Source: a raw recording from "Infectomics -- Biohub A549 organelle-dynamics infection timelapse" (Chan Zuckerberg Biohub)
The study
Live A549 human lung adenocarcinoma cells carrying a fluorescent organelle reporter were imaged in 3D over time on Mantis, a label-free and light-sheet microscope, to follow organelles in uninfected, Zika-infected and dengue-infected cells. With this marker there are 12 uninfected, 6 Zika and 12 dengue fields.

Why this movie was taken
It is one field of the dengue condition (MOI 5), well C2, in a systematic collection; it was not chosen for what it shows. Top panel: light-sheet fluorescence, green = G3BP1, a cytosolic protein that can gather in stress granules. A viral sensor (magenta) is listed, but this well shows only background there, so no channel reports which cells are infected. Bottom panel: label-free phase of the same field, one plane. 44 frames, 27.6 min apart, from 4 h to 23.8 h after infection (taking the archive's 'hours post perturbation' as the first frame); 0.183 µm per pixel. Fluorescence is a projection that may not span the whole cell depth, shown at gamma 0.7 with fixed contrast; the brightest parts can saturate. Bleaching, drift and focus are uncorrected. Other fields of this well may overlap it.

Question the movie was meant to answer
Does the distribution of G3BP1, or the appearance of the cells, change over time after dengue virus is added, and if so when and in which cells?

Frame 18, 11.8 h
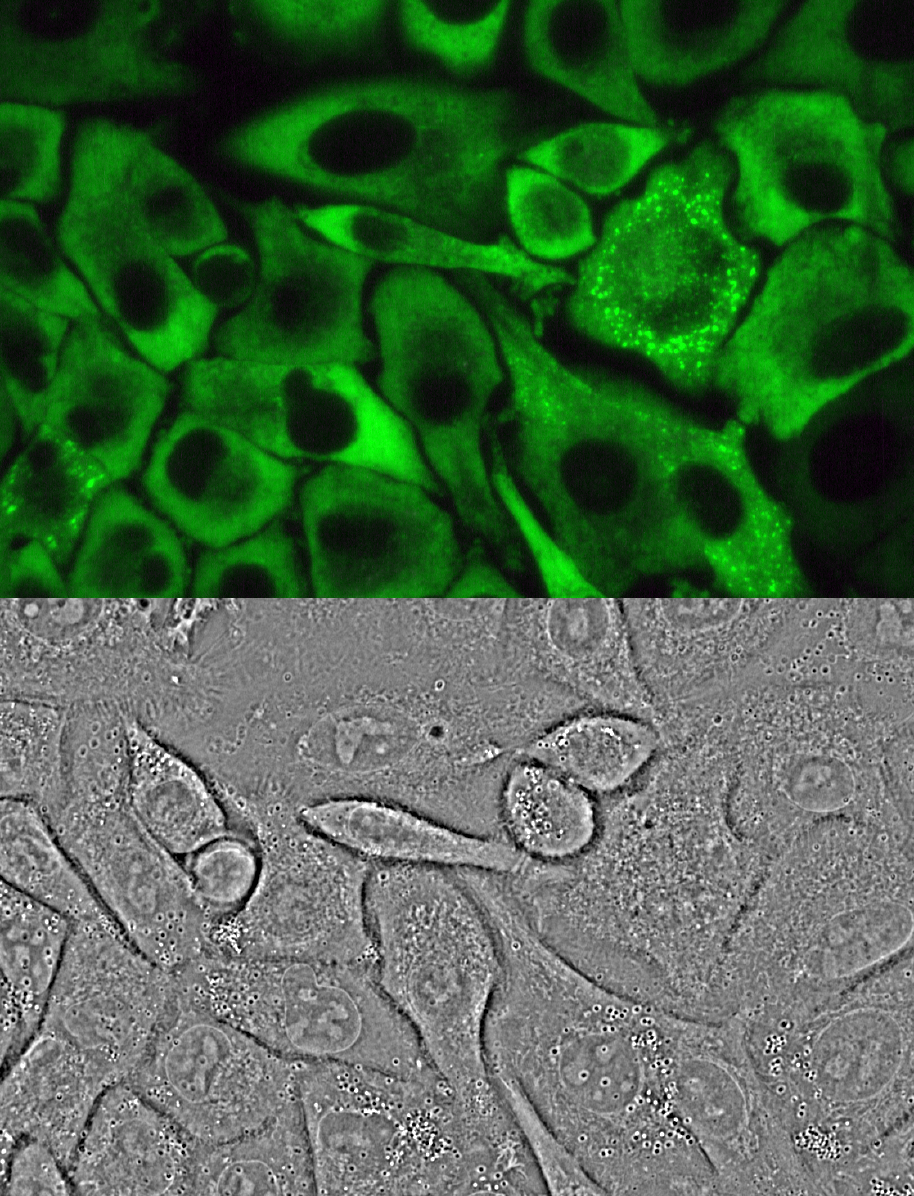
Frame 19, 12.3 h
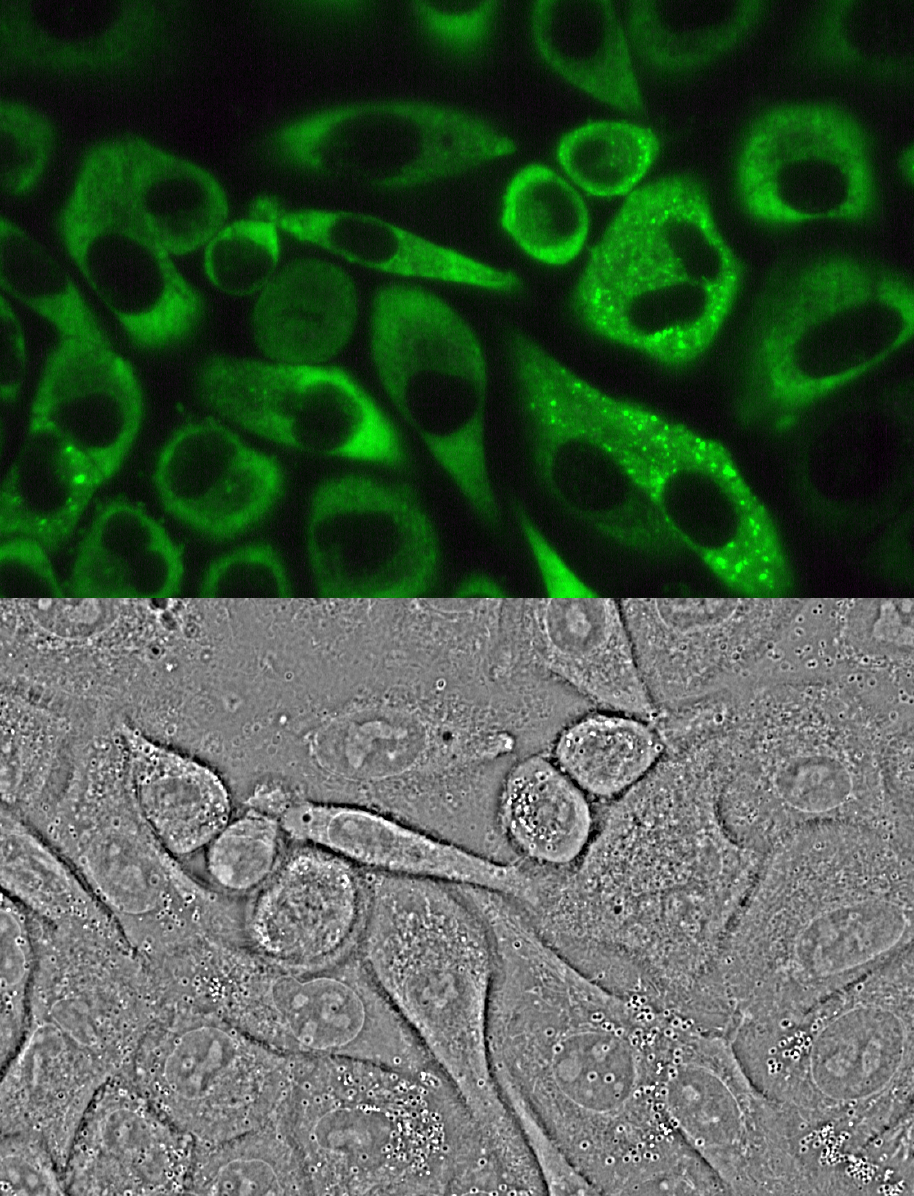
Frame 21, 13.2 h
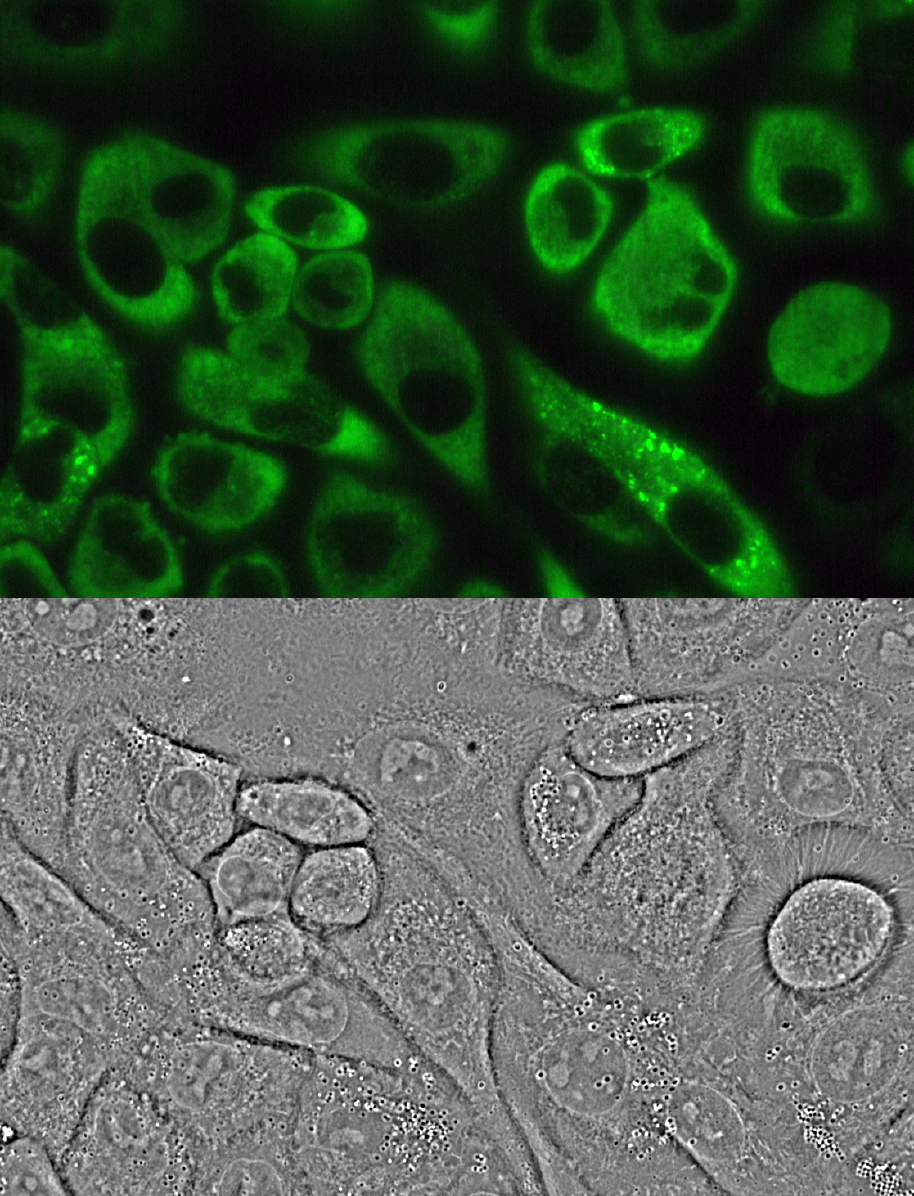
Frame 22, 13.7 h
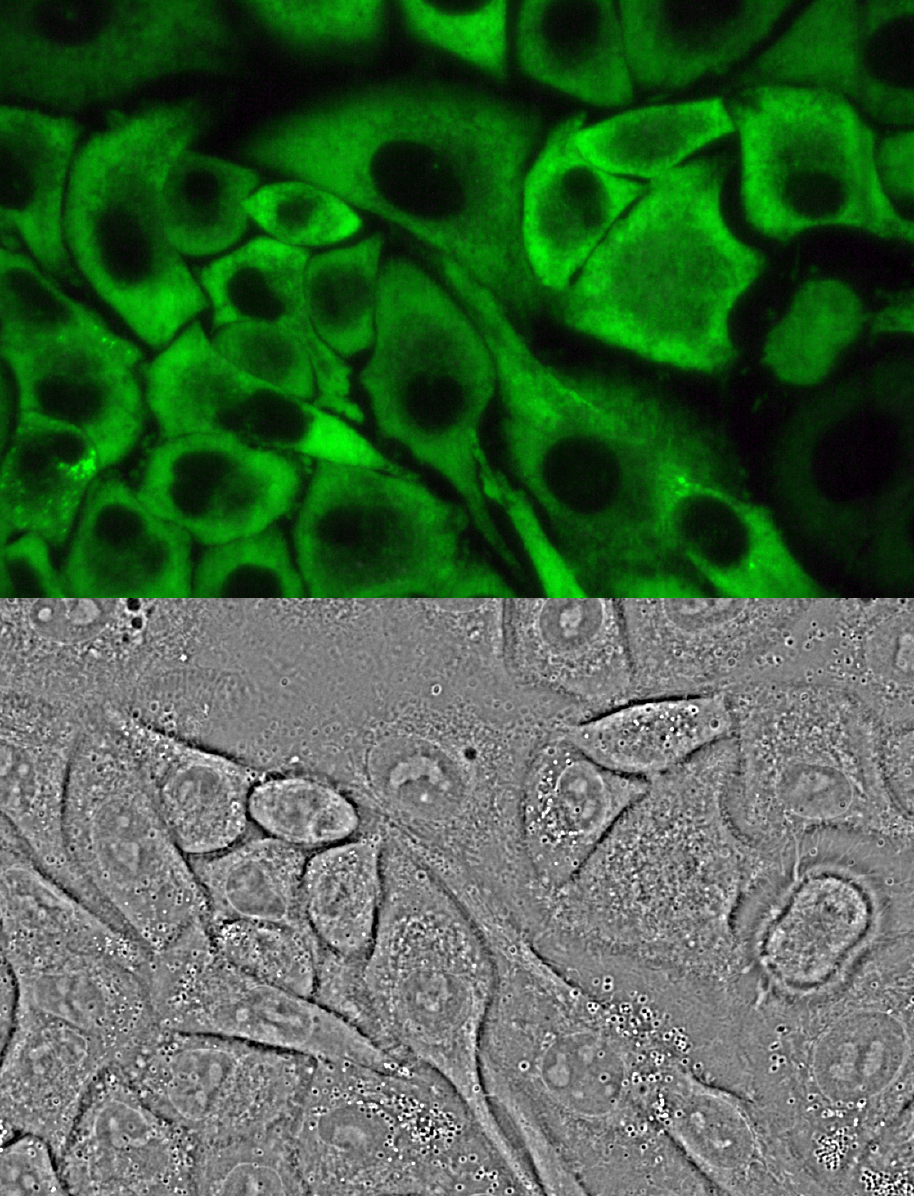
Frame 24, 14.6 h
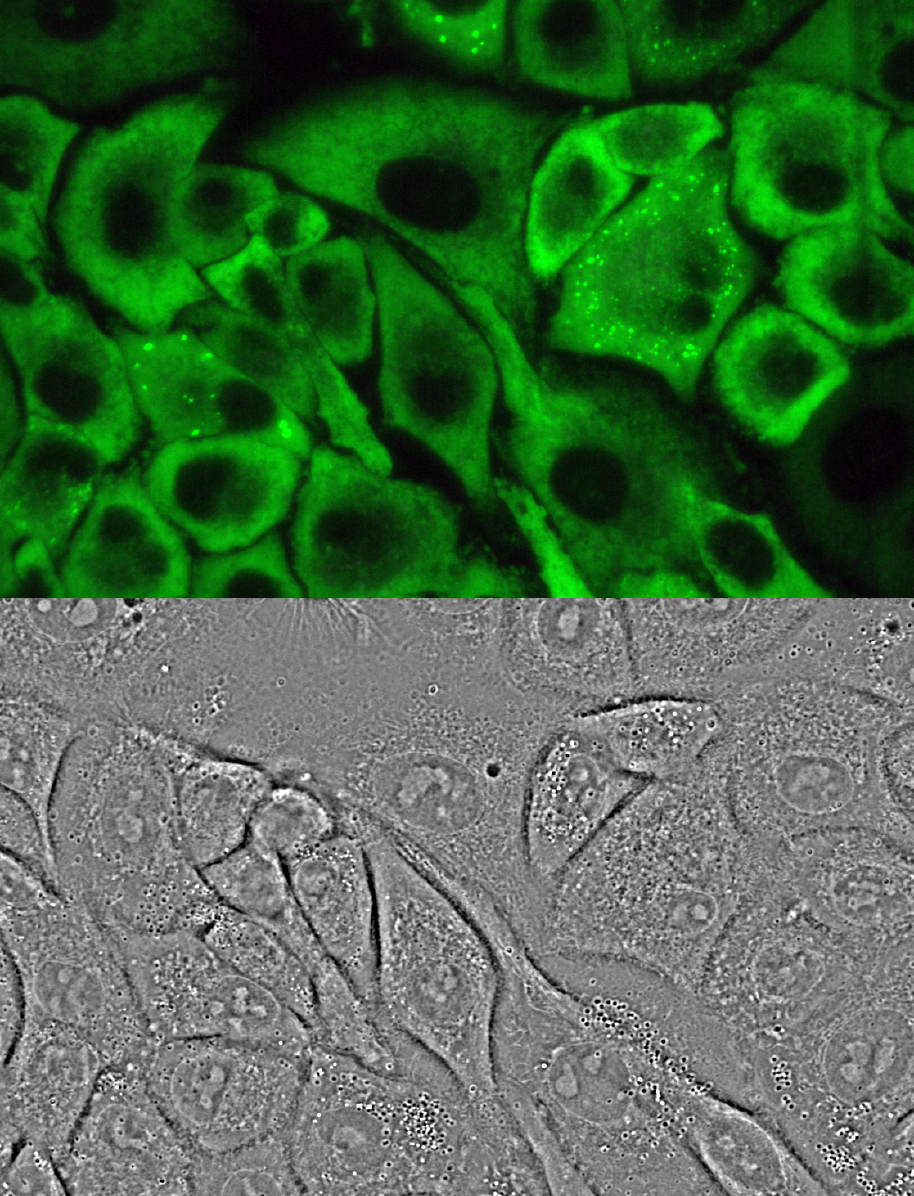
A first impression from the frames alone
Two unlike rounds of G3BP1 condensation in one cell, the second longer, drawn inward and ending in death. Frames show many peripheral foci at 11.8 h, smooth G3BP1 at 12.7-14.1 h, new foci at 14.6 h, and collapse by 17.4 h. The second set lasts over two hours and gathers over and around the nuclei, leaving smooth outer cytoplasm even when the cell outline is broad again at 16.4-16.9 h. Cycles of translational arrest are known in other virus-infected cells. Inference: recovery may fail in the second round, and inward gathering may mark a terminal arrest. This is one cell, and infection is unknown.

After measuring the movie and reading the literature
Cell clumps stress protein twice, then dies
In a culture given dengue virus, one large cell formed specks of a stress protein, cleared them, formed them again, drew the second set in towards its nuclei and then died; of four cells seen to go through two rounds three died and one did not, and only this one showed the inward gathering before death.

Untested here: which cells are infected, whether translation stopped, and whether the foci are true stress granules. The general claim, that a second round drawn inward marks terminal arrest, lacks a census and meets counterexamples. What follows is one well-measured cell.

G3BP1 is a cytosolic protein that condenses into granules when translation initiation is blocked (established knowledge). In this dengue-condition field, a large cell with two nuclei or one lobed nucleus shows no foci by eye for 16 frames and none by count at frame 17. It then has 107 foci at 11.8 h, 56 at 12.3 h, under 10 from 12.7 to 14.1 h, and 62-77 from 14.6 to 16.9 h. At 17.4 h it is blebbed and collapsed. The focus rose at frames 19-21, but frames 22-23, almost free of foci, are at the level of 18 and 24, so two rounds are real.

The second round lasts longer: at least 2.3 h, against under about 1.4 h. It begins as peripheral as the first (depth rank 0.35 against 0.41). Ninety minutes later it is central (0.67), the outer-half share falling from 73% to 23%, with similar cell area. Phase texture also becomes more central late, but modestly, and was already at 0.68 at frame 22. The projection cannot separate 'towards' from 'above' the nuclei, and the sampling cannot separate movement from edge loss plus central gain.

By eye, four cells go through two rounds. Three die after the second (this one, one in another dengue field, one in the Zika field); the spindle cell lives to the end. Inward gathering was seen in this one only of the three that died. A cell with foci ringed round its nucleus cleared them and later divided, another carried foci for over 8 h alive, and four died after their foci faded or thinned. Automatic counts in the comparison cells were weak.

Raw foci counts end higher in the four dengue and one Zika movies than in the one uninfected movie, but that field is sparse, and per cell cover its early counts are as high as the ends of two infected movies. No burst is visible in it. A virus link is plausible, not proved.

G3BP1-GFP A549 cells with Sendai virus already show asynchronous assembly and disassembly, with recovery in some and death in others (PMC10695362). Sporadically oscillating granules with dengue are mentioned in PMC5225315. The record has no paper. What is left as new is the inward shift within a second round in one cell; a switch of granule type (abstract only) is possible and untested. Next: 3D stacks, an infection marker, granule-type markers, and a blind census.

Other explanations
1. Focus jump creates the gap. About 3%: frames 22-23 share the focal level of 18 and 24 and are nearly clean.
2. Directed transport of granules to the nuclei. About 15%: central foci increase, but 27.6 min sampling cannot separate movement from edge dissolution plus new central foci, or from a change of height under the projection.
3. Round 2 is a different granule type, such as RNase L-dependent bodies. About 15%: discrete foci in cytoplasm that looks unusually smooth (by eye); such bodies are described as small, punctate and stress-granule-like (abstract only). Granule size and cytoplasm smoothness were not measured and no marker tells the types apart.
4. Light or culture stress without virus. About 10%: no visible burst in the 1 uninfected field viewed, but that field is sparser, in another well, and its early normalised counts are not low.
5. The second round itself commits the cell to death. About 10%: 3 of 4 two-round cells died, 1 lived on to the end of the film. The cells were found by eye, not sampled.
(These are not exclusive; 2, 3 and 5 could hold together with the main explanation.)

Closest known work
Nearest opened: PMC10695362 (passages), live A549 cells with G3BP1-GFP during Sendai virus infection with copy-back genomes. Same: asynchronous assembly and disassembly; some cells clear granules, others form them and die. Differs: virus; the passages read do not report radial position or compare first and second rounds in one cell. Left as new: only the inward shift within a second round in one cell before death.
PMC5225315 (passages): dengue and Zika in human cells. It says its authors had earlier found that dengue induced 'few sporadically oscillating' stress granules in Huh7, but its own eIF3B staining found none in dengue-infected Huh7. Same: recurrent granules with dengue. Differs: cell line, frequency, no link to death in the passages read.
Ruggieri et al. 2012 (PMC3873964; NOT opened, seen as a citation): oscillating translation and stress granules in virus infection, probably the closest principle.
PMC13497286 (passages): live G3BP1 imaging with a coronavirus and an alphavirus; population averages, timing and dissolution.
PMC12197577 (opened): review of live flavivirus imaging; no match for stress granule, G3BP1 or oscillation.
PMC7008361 (abstract only): RNase L-dependent bodies distinct from stress granules.

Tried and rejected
Focus artefact for the gap: rejected by matching focal levels. Cell shrinkage as the cause of the inward shift: rejected, area similar. Loose spot threshold: too many texture and edge peaks, replaced. Measurements that went against my reading or did not help: automatic counts in the three comparison cells separate the rounds poorly. Small C2_002000 cell: 7 at frame 23, 0-4 in the gap, 3-8 at frames 36-40. Zika cell: 32-34 at frames 24-25, 12-21 at 27-33, 26 at 34, 31 at 35, but baseline 6-20 at 20-23. Spindle cell: 23-42 at frames 18-21, 10-14 at 22-25, then only 11-22 at 26-44, so its second round overlaps the gap values and rests on the images; its region was also only approximate after frame 28. The phase ratio was already 0.68 at frame 22. Normalised counts in the uninfected field are not clearly lower at the start. Not run: radial position in other cells, blind census of rounds and deaths, granule size.

